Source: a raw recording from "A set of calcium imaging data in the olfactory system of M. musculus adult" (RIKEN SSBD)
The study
In vivo two-photon GCaMP imaging of the adult mouse olfactory system, from sensory neurons to mitral/tufted cells, comparing activity during nasal airflow and during odors at several dilutions.

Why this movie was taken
It is one trial of a concentration series that includes a blank and acetophenone at 1:300, 1:900, 1:2700 and 1:8100, made to compare activity across odor strengths. This trial is 1:8100, the weakest of those listed (odor and dilution inferred from the file label). The mouse is tracheotomized, with artificial sniffing at one cycle per 0.6 s (inferred). GCaMP3 brightens when calcium rises; the imaged structures are inferred to be mitral/tufted cell dendrites in glomeruli. Both panels show the same 505 x 24 µm strip. Top: gray fluorescence, lightly smoothed. Bottom: dF/F against the 48-53 s mean, 4 µm blur: black no change, red +30%, yellow +80%, white +150% or more, blue -25%, cyan -50%. Frames are 0.111 s apart, each the mean of 3 scans, covering 48.0-69.8 s of a 73 s recording. Stimulus times are not recorded; onset at about 55 s is inferred from other sampled trials in the series, and the end is unknown. There is no breathing trace and no motion or bleaching correction, so drift or focus shifts can change dF/F.

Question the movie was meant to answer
Does fluorescence in this strip change around the inferred odor time or with the sniff cycle at this dilution, and if so where, in which direction and for how long?

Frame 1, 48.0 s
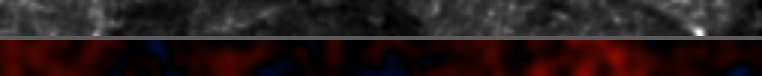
The strip cuts across what are probably several glomeruli of the olfactory bulb, where mitral and tufted cells spread their apical dendritic tufts. In other work, the axons of sensory neurons expressing one odorant receptor converge on each glomerulus and release glutamate onto these tufts, while periglomerular and short-axon cells limit both that release and the tufts' response. Depolarization and spikes let calcium into the dendrites, where GCaMP3 reports it with a lag and smooths fast firing. Sensory neurons can also respond to airflow itself, so artificial sniffing may drive the tufts every 0.6 s before any odor arrives. The trial asks whether dilute acetophenone adds excitation, suppresses activity or changes that rhythm, and in which glomeruli.

The inferred odor onset is still about 7 s away, so this is the airflow-only state. Resting GCaMP3 marks patches of textured neuropil separated by dimmer gaps, plus one compact bright spot that could be a process or a small cell body. Calcium signal is already uneven: one broad neuropil patch sits roughly 10-15% above its own baseline mean, with weaker rises elsewhere and a few slight dips. That could be a sniff-driven or spontaneous upswing, but a single frame cannot separate it from noise or a focus shift.

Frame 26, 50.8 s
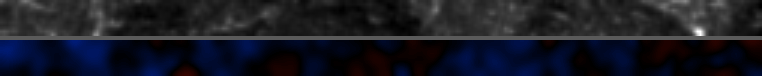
Before the inferred odor onset, the tufts follow the airflow: left-end calcium rises and falls once per 0.6 s sniff, swinging about 8% either side of its baseline. It peaks at about 48.6, 49.2, 49.8, 50.3 and 51.0 s, with troughs between, and most bright patches join in more weakly. The bright-spot patch follows the same rhythm on top of a slower drift, falling about 12% low at 48.9 s and reaching about 15% above baseline at 49.9 s, the largest rise here. A wider upswing follows at 50.3 s, a dip at 50.7 s, and the next rise is under way.

Because the structures stay in place and the extra rise at 49.9 s is confined to one patch, lateral drift or a strip-wide focus shift explains it poorly. Airflow-driven input through mechanosensitive sensory neurons is plausible for the rhythm, and variable input to one glomerulus for the larger rise. In other anesthetized mice, most tufted cells lock their calcium to the sniff without odor (PMC7378796). These swings of about 10-15% are the background that any odor response must exceed.

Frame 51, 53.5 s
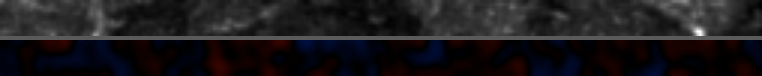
Still before the inferred odor onset, neuropil at the two ends of the strip keeps rising and falling together with the 0.6 s sniff, while the dim middle hardly joins in. Both ends peak about 5-10% above baseline near 51.5, 52.2, 52.8 and 53.4 s and fall about 5-9% below it between, and they are now back near baseline. At 52.9-53.0 s a rise of 5-10% lingered in a narrower part of the bright neuropil right of the middle after the ends had fallen, so the patches are not perfectly in step.

Shared airflow input to several glomeruli could produce this, probably through airflow-sensitive sensory neurons. The regular period over four successive cycles fits the artificial sniffing much better than spontaneous activity. Structures hold their lateral positions, but slight axial movement could also dim separated patches together.

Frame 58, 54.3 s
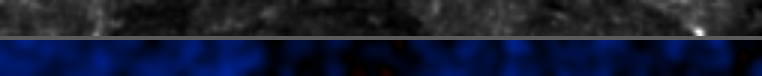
With the inferred odor onset still about 0.7 s away, the tufts go through another rise and fall that fits a single sniff cycle. Left-end calcium was about 8% low at 53.6 s, rose to about 5-10% above baseline by 54.0 s, with less at the right, then was low again by 54.2 s. Now the left end sits about 9% below baseline and most other patches 5-8% below, while the dim middle hardly changes. The neuropil around the compact bright spot was still raised at 54.1 s, when the left end had returned to baseline, so its glomerulus may follow airflow input slightly later.

The dips lie about 0.6 s apart and continue the regular series before them, which strengthens the sniff-locking idea. The fall within about 0.2 s is quick for GCaMP3, so slight rhythmic axial movement may contribute. Dips of about 10% are thus ordinary before odor, and one of that size later could not by itself be called odor inhibition.

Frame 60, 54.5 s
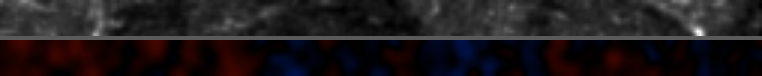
The tufts on the left recover first as the next airflow-driven upswing begins, still about 0.5 s before the inferred odor onset. Calcium signal across the left third climbs from about 9% below baseline at 54.3 s to near baseline at 54.4 s, and is now about 4% above it. The neuropil right of the middle and that around the compact bright spot were still about 7% low at 54.4 s. The bright-spot patch is now at baseline, the part of the right-hand neuropil nearest the middle remains slightly low, and the tissue between them is weakly raised.

This rise comes about 0.5-0.6 s after the 54.0 s peak, as expected if a 0.6 s sniff cycle drives it. The bright-spot patch lags the left end slightly again, which supports a marginally later phase for its glomerulus, perhaps through differences in sensory input or local inhibition. Staggered recovery argues against a uniform focus shift, but not against slight tilting of the tissue.

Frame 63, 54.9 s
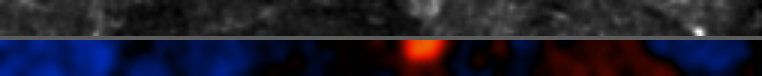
A small group of tufts beside the dim middle abruptly gains calcium, close to the inferred odor onset. Its GCaMP3 signal is near or slightly below baseline through 54.8 s, then about 40-50% above it one frame later, well beyond the earlier swings of 10-15%. The raised area is roughly 25 µm across and cut off by the strip's edge, so it could be part of a glomerulus or the tuft of one cell. Synchronous input from odor-activated sensory neurons is plausible, but a spontaneous burst remains possible until it persists or repeats.

Meanwhile the left-end neuropil has fallen to about 12% below baseline, 0.6 s after its last dip, further supporting sniff-locking, and the focal rise was absent at that previous dip. The bright-spot patch falls with it, so any lag between them is shorter than a frame. Right-hand neuropil next to that patch is weakly raised, so a uniform focus shift fits poorly; local movement is not excluded. The left dip is only slightly deeper than the earlier ones, so it is not yet evidence of odor inhibition.

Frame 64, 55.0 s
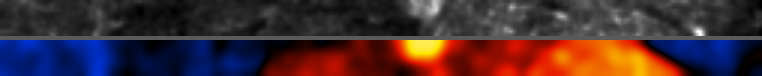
Excitation now spreads from that small group of tufts to a much wider set, as expected if odor-driven sensory input is arriving in several glomeruli at about the inferred onset. The focal tufts climb further, from about 40-50% to roughly 90-100% above baseline, so their rise was not one-frame noise. About 0.1 s behind them, the neuropil right of the middle jumps from about 5% to roughly 35-60% in its farther part and 10-25% near the focal tufts, and the dim middle gains a weaker 10-25%. The stagger may reflect differing receptor sensitivity or sensory drive.

The left end and the bright-spot patch stay about 10-15% low, with a sharp edge between that patch and the excited neuropil that probably follows a glomerular border. This selectivity and the unchanged structure positions argue against a focus shift. The left end had begun recovering at this phase of the last sniff but now sinks slightly further, so its delay could be early suppression or simply timing jitter. Persistence over further sniffs would separate odor from a burst.

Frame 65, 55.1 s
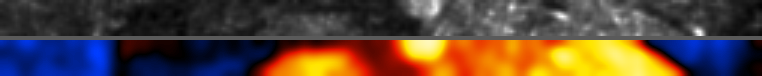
Odor-like excitation recruits another distinct set of tufts: calcium in the dim middle neuropil climbs from about 10-25% to roughly 45-80% above baseline within one frame. Its raw fluorescence brightens too, so this is not just a ratio inflated by a dark baseline. This tissue barely followed earlier sniffs, so newly arriving odor-driven input explains it better than a stronger airflow response. Its rounded edge, and a weakly active gap before the focal tufts, suggest a separate glomerulus that joins slightly later, perhaps through lower receptor sensitivity. The focal tufts and the neuropil to their right also climb, to about 100% or more in places.

The left end sinks to about 16% low, although it was about 4% above baseline one sniff cycle earlier. That missed upswing strengthens the case for suppression, possibly through short-axon and periglomerular cells or weaker sensory drive, but a delayed sniff response or local movement remains possible. The bright-spot patch also falls to about 15% low, behind the same sharp border.

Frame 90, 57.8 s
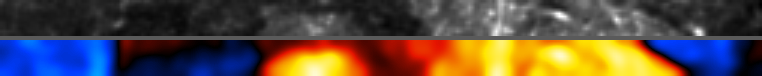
Odor-like excitation persists over more than four sniffs and follows each one. The dim-middle glomerulus and the neuropil right of the middle swing by roughly 30-40% every 0.6 s, with troughs near 56.0, 56.6, 57.2 and now 57.8 s, so the present drop is a sniff trough rather than adaptation. Within the sniff the focal tufts peak first, the far right-hand neuropil about 0.1 s later and the dim middle last, matching the order of first recruitment. The focal tufts peak near 150% at 55.5 s, then decline to about 30%, while the dim-middle core reaches about 145% by 55.6 s and holds. A thin process in the right-hand neuropil stands out from about 55.6 s, probably one dendrite. Active neighbours make odor removal a poor explanation for the focal decline; receptor adaptation or local inhibition is more plausible.

The left end sinks to about 20-25% low and stays there, its sniff swing reduced to 1-2%. In a blank trial of this strip it keeps its full rhythm, so odor probably suppresses it. In other work, suppressed mitral/tufted calcium nearly always came with reduced glutamate input (PMC8059884), so reduced sensory drive is at least as likely as lateral inhibition. The bright-spot patch also lies about 20-25% low.

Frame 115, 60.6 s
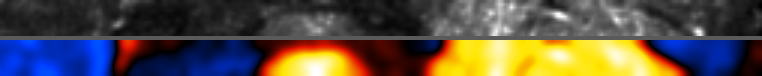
Sustained odor-like excitation now outlasts the response of the focal tufts beside the dim middle. Their calcium falls from about 40% above baseline at 58.0 s to near or slightly below it by 60.2 s, while the adjoining neuropil stays high across a sharp border. Raw fluorescence fades there too. Odor is therefore probably still present, and local inhibition or adaptation of this unit's own sensory input would explain its transient response.

The dim-middle glomerulus and the neuropil right of the middle keep swinging with every sniff, reaching about 100-145% at peaks such as 58.7, 59.3, 59.9 and 60.5 s and sagging between them, with peaks and troughs only slightly lower by 60.3 s. Airflow therefore still paces the odor drive, with little adaptation.

The left end stays about 20-25% low, keeping only a 1-2% sniff ripple. Artificial sniffing has not changed, so this near-loss of its rhythm argues against tissue movement as its main source. The bright-spot patch is shallower, about 10% low, at several of its excited neighbours' peaks and about 20% low between, so residual sniff input may ride on its dip. In a blank trial this patch also slips 15-20% low over these seconds, so its late dip cannot be assigned to odor.

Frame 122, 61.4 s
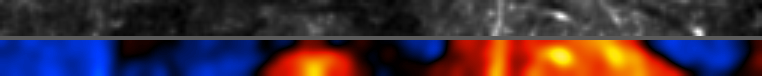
The odor-driven excitation weakens in several glomeruli together. The dim-middle glomerulus falls from a core above 120% to about 50-70%. The neuropil right of the middle falls from roughly 80-120% to 10-35% near the focal tufts and 40-90% farther away, and raw fluorescence fades in both. Troughs at 60.3 and 60.8 s are one sniff apart and each is followed by an upswing, but after a weak peak at about 61.1 s calcium falls steadily, already well below either trough. Sensory drive is probably dwindling, through odor removal or adaptation; the next sniffs should help separate these.

The excited neuropil splits as it fades. Its right part rebounds to about 80-130% at 61.1 s, while the part near the focal tufts barely recovers, then drops to about 20%. These may be neighboring glomeruli or differently driven tufts. The thin process and compact dendritic spots keep more calcium, perhaps through stronger late firing or slower clearance.

The left end eases from about 25% low at 60.8 s to about 17% low at 61.2 s, a larger upswing than earlier in the odor response, and is now about 19% low. Its suppression may be starting to lift with the falling excitation. The bright-spot patch remains about 15-20% low.

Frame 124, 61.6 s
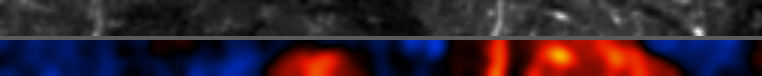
The excited glomeruli keep losing calcium while the suppressed tufts begin to recover, as expected if odor drive and the suppression it brings are waning together. The dim-middle glomerulus falls to about 25-40% above baseline. The neuropil right of the middle falls to about 5% near the focal tufts and 20-55% farther away, with the thin process and compact dendritic spots still highest. The upswing due at this phase of the sniff is missing, which favors dwindling sensory drive, although odor removal and adaptation remain hard to separate.

The left end is still about 18% low at 61.5 s, then rises within one frame to roughly 5-10% low. A thin process there, probably a dendrite, brightens along its length in raw fluorescence. Airflow-driven input may be returning as suppression lifts: the step is about the size of one pre-odor sniff upswing and comes when such an upswing is due. The bright-spot patch also recovers, to about 10% low. The opposite changes argue against a uniform focus shift, but the left end's step needs to persist or repeat.

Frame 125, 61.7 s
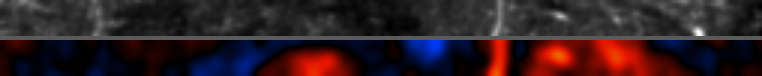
Airflow-driven activity is probably returning to the suppressed tufts as inhibition lifts or sensory drive returns. The left end holds its step and climbs further, from about 5-10% low to around baseline, with small areas about 5% above, so it was not one-frame noise. The bright-spot patch follows about a frame later, from roughly 10% low to near baseline. Both rise about 0.3 s after the 61.4 s low, where a sniff upswing would be expected, but only the next cycles can show whether the recovery lasts.

Excitation gains nothing from this upswing: the dim-middle glomerulus slips to about 30% at its core and the far right-hand neuropil to about 10-40%, consistent with fading odor drive. Recovery is also uneven. The neuropil just left of the dim-middle glomerulus stays about 5-10% low, and the focal tufts sink to about 15-25% below baseline. That undershoot in a unit first excited by the odor suggests lingering local inhibition or reduced sensory release, and argues against a uniform focus shift.

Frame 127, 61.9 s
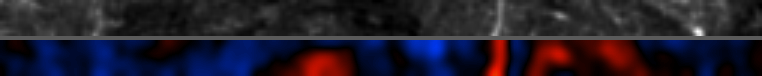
The left-end tufts probably regain their airflow rhythm as odor-driven excitation fades. Their calcium slips from around baseline at 61.7 s to about 6% low on average, so that upswing was not a lasting return to baseline. A rise and fall this short fits one sniff. The pre-odor dips at 53.7, 54.3 and 54.9 s, extended at 0.6 s, predict troughs near 61.5 and 62.1 s. The low before the step matches the first, although small period errors accumulate over eleven cycles. How deep the coming trough goes will show whether suppression has really lifted.

The excited tufts lose calcium over the same frames. The dim-middle core falls from about 30% to 20%, and the far right-hand neuropil to about 10%, while the thin process stays near 25%, perhaps from slower clearance. The focal tufts stay about 17% low, and the bright-spot patch stays near baseline or slightly low. A shared sniff downswing on waning drive fits best; slight axial movement could add to it.

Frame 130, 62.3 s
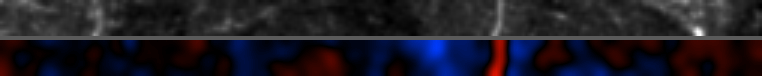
The left-end tufts appear to have regained their airflow rhythm now that the odor-driven suppression has largely lifted. Their calcium bottoms at about 13% below baseline at 62.1 s, the predicted trough, is still low at 62.2 s and is now back at baseline, about one sniff after the 61.7-61.8 s upswing. This dip is only slightly deeper than those before odor, so ordinary sniffing on a nearly recovered baseline can explain it. The bright-spot patch dips with it, then reaches about 5% above baseline.

The excited glomeruli miss this upswing: the dim-middle core falls to below 10%, and the far right-hand neuropil to baseline. Odor removal is now the likelier cause, although adaptation could also relieve the suppression. The focal tufts stay about 15-20% low and hardly follow the sniff, so their suppression outlasts their neighbours'. The thin process holds near 25%, barely declining, so slow clearance alone explains it less well than continued firing or a slight axial shift.

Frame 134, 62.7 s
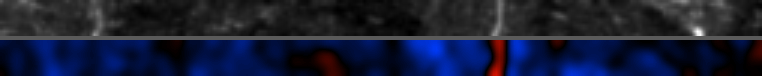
The left-end tufts complete another sniff cycle, so airflow-paced activity now outlives the odor-driven excitation. Their calcium peaks a few percent above baseline at 62.4 s, passes baseline at 62.5 s and falls to about 7% low by 62.6-62.7 s, the predicted trough. A second ordinary-sized swing supports lasting release from suppression rather than a brief rebound. The bright-spot patch also peaks at 62.4 s but falls more slowly and less, ending near baseline, perhaps because its sensory drive lasts longer within the sniff.

The neuropil right of the middle slips to about 5-13% low, in its nearer part already below its deepest pre-odor dip, so an undershoot may be beginning there. Only a small part of the dim-middle glomerulus stays slightly raised. The focal tufts remain about 20% low throughout, so their undershoot still hardly follows the sniff. The thin process stays about 20% high while its flanks dip, consistent with continued firing in one dendrite, although a small axial shift could also hold it brighter.

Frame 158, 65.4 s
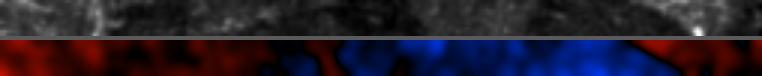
The odor map has partly inverted: tufts suppressed during the odor now follow airflow, while formerly excited neighbours sit in a lasting undershoot. Left-end calcium completes regular 0.6 s cycles, peaking about 6-10% above baseline at 62.9, 63.6, 64.2, 64.7 and 65.4 s and falling about 7% below it between, as before odor. The bright-spot patch swings with it and reaches its highest value, about 13% above baseline, at 62.9 s.

The neuropil right of the middle stays about 10% low on average and up to 15-17% in places, even at these peaks, and its part toward the bright-spot patch no longer follows the sniff. Local inhibition, reduced sensory release or afterhyperpolarization could hold it down. The old sharp border returns with opposite signs, which argues against uniform bleaching or focus shift.

The thin process loses its remaining calcium between 62.7 and 63.8 s and fades into its surroundings, so its dendrite probably stopped firing, although a local axial shift could contribute. The focal tufts stay about 15-20% low, and a small part of the dim-middle glomerulus remains slightly raised.

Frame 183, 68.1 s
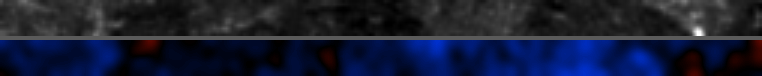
The bulb settles into a lasting after-state, in which the once-suppressed tufts keep following airflow and their formerly excited neighbours stay low. The left end cycles every 0.6 s, reaching about 6-10% above baseline at 65.9, 66.6, 67.1 and 67.7 s and 6-9% below it between, with a trough just passed at 68.0-68.1 s. Four unbroken cycles at the pre-odor size and period make sniff-locking firm. The bright-spot patch follows with swings of similar size, less uniform.

The undershoot is uneven. The neuropil right of the middle stays about 12% low toward the bright-spot patch and shows almost no sniff swing. Its part nearest the focal tufts recovers slowly, touches baseline at 67.8 s, then sinks again, so weak airflow input probably rides on its undershoot. The focal tufts stay roughly 10-17% low, slightly less than before, with a faint sniff swing returning. After several seconds, brief afterhyperpolarization alone seems unlikely; sustained inhibition or reduced sensory release fits better, although a slow local axial shift cannot be excluded.

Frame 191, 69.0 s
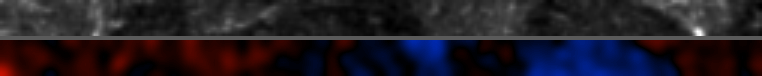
Airflow paces the recovering tufts through two more sniff cycles while a narrower set of formerly excited tufts stays suppressed. Left-end calcium rises from about 7% low at 68.1 s to 7% above baseline at 68.4 s, falls to about 6% low at 68.7 s and is 5-6% above again at 68.9-69.0 s. Both troughs and both peaks match the phase set at 62.4-62.7 s. The climb within about 0.2 s is quick for GCaMP3, so sniff-linked tissue movement may add to it, although the swing nearly vanished during the odor while sniffing continued. The bright-spot patch swings less.

The undershoot is now splitting. Neuropil just right of the focal tufts dips about 6% below baseline, then returns to or slightly above it at both peaks, so its airflow response is probably returning. Tissue toward the bright-spot patch remains about 10-12% low behind its sharp border, with almost no sniff swing, and the focal tufts stay about 13-17% low with only a small one. Lasting local inhibition or reduced sensory release still fits these, although slow axial drift remains possible.

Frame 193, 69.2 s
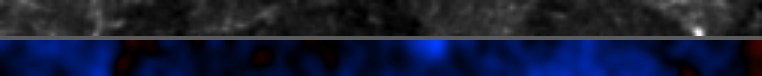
Between sniffs, the airflow-driven tufts lose their calcium again, so for a moment most of the strip is low and the inverted odor map almost disappears. Left-end GCaMP3 signal falls from about 5% above baseline at 69.0 s to about 4% low one frame later, then to about 9% low, heading into the trough predicted near 69.3 s. The neuropil between the left end and the dim middle keeps a weak rise at 69.1 s and loses it by 69.2 s. The bright-spot patch also slips, from slightly raised to about 6% low. These staggered declines probably reflect different sensory timing and argue against a uniform focus shift, although so fast a fall is hard for GCaMP3 alone and movement may add to it.

The neuropil just right of the focal tufts dips about 6%, as it did at the last trough, supporting its regained airflow response. The focal tufts stay about 18% low, deepening by a few percent with this trough, and tissue toward the bright-spot patch about 10% low, so their suppression persists whatever the sniff phase.

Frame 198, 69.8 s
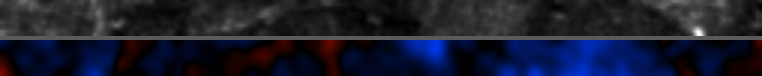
Airflow drives the recovered tufts through one more full sniff cycle, while the suppressed tufts still do not recover. Left-end calcium climbs from about 9% below baseline at 69.2 s to about 8% above at 69.6 s, the predicted peak, and is about 4% low by 69.8 s, just before the next expected trough. The bright-spot patch rises and falls with it, within a frame. Neuropil between the left end and dim middle stays raised longer, keeping a weak signal along a slanted band, perhaps because its sensory input arrives later.

The neuropil just right of the focal tufts rises from about 6% low to baseline by 69.6-69.7 s, a weak airflow response. The focal tufts remain about 15-18% low and tissue toward the bright-spot patch about 10% low at every phase. Their undershoot has thus lasted roughly 7-9 s, favoring prolonged inhibition or reduced sensory release, though slow axial drift is not excluded. Dilute odor therefore probably excited some glomeruli, suppressed the left-end tufts, and left an aftereffect that outlasts this record.

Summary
In the olfactory bulb, sensory neurons that share a receptor drive mitral/tufted tufts within one glomerulus, and local interneurons inhibit those tufts and limit sensory release. Here, GCaMP3 reports calcium in tufts of what are probably several glomeruli. From 48.0 to 54.8 s, left-end and bright-spot tufts swung about 8% either side of baseline every 0.6 s, probably paced by airflow. At 54.9 s the focal tufts rose abruptly, and by 55.1 s the neuropil to their right and the dim-middle glomerulus had joined. The focal tufts peaked near 150% at 55.5 s and were back at baseline by 60.2 s, while the other two kept swinging with every sniff around 80-110% until about 61 s. The left end fell to 20-25% low and nearly lost its rhythm; the bright-spot patch was 10-25% low. From 61.6 s both recovered and resumed ordinary sniff swings as excitation faded. The focal tufts then stayed about 15-20% low and part of the right-hand neuropil about 10-12% low through 69.8 s, a probable aftereffect.

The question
Yes: fluorescence changes near the inferred onset, in both directions, and with the sniff cycle. Increases of roughly 90-150% start at 54.9-55.1 s in the focal tufts, dim-middle glomerulus and right-hand neuropil, lasting about 5 s in the first and 6-7 s in the others. The left end is low from 54.9 to about 61.6 s, two to three times deeper than its brief pre-odor dips. Sniff-locked change (period 0.60 s) appears before, during and after: in the left end and bright-spot patch without odor, and in the excited glomeruli during it. In the blank trial of the same strip, the excitation, left-end suppression and undershoots are absent, and the left rhythm continues; at 1:300 to 1:2700 all three recur. Acetophenone is therefore the likely cause, and the strip's main responses depend little on dilution over this range. The bright-spot patch is the exception: it also sinks about 15-20% in the blank, and at 1:300 it becomes excited, so its late dip here cannot be assigned to odor. One trial per condition, no stimulus or breathing trace and no motion correction still limit this.

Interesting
First, the focal tufts respond first, peak earliest in each sniff, fade while neighbours stay active, then drop 15-20% below baseline until the record ends. Strong early drive may recruit lasting inhibition or depress sensory release. I am confident of the time course, which recurs at every dilution, but not the cause; imaging sensory terminals alongside the tufts, with GABA receptors blocked, would help separate these.

Second, the left-end tufts' sniff swing shrinks from about 7.5% to 1.5% during the odor and returns in full from 61.6 s. Because sniffing continues, tissue movement explains this poorly. Lateral inhibition may gate airflow input, but in other work suppressed mitral/tufted calcium nearly always came with reduced glutamate input (PMC8059884), so the airflow drive itself may be reduced. Confidence in the loss is high, in the cause low; imaging sensory terminals or glutamate in this glomerulus, and silencing short-axon cells, would test it.

Third, a thin process in the right-hand neuropil brightens from about 55.6 s, stays about 20% high at 62.7 s while its flanks dip, and fades by 63.8 s. One dendrite may fire later and longer than its neighbours. Confidence is low to moderate, since an axial shift could contribute; volumetric imaging with recording from the parent cell would test it.

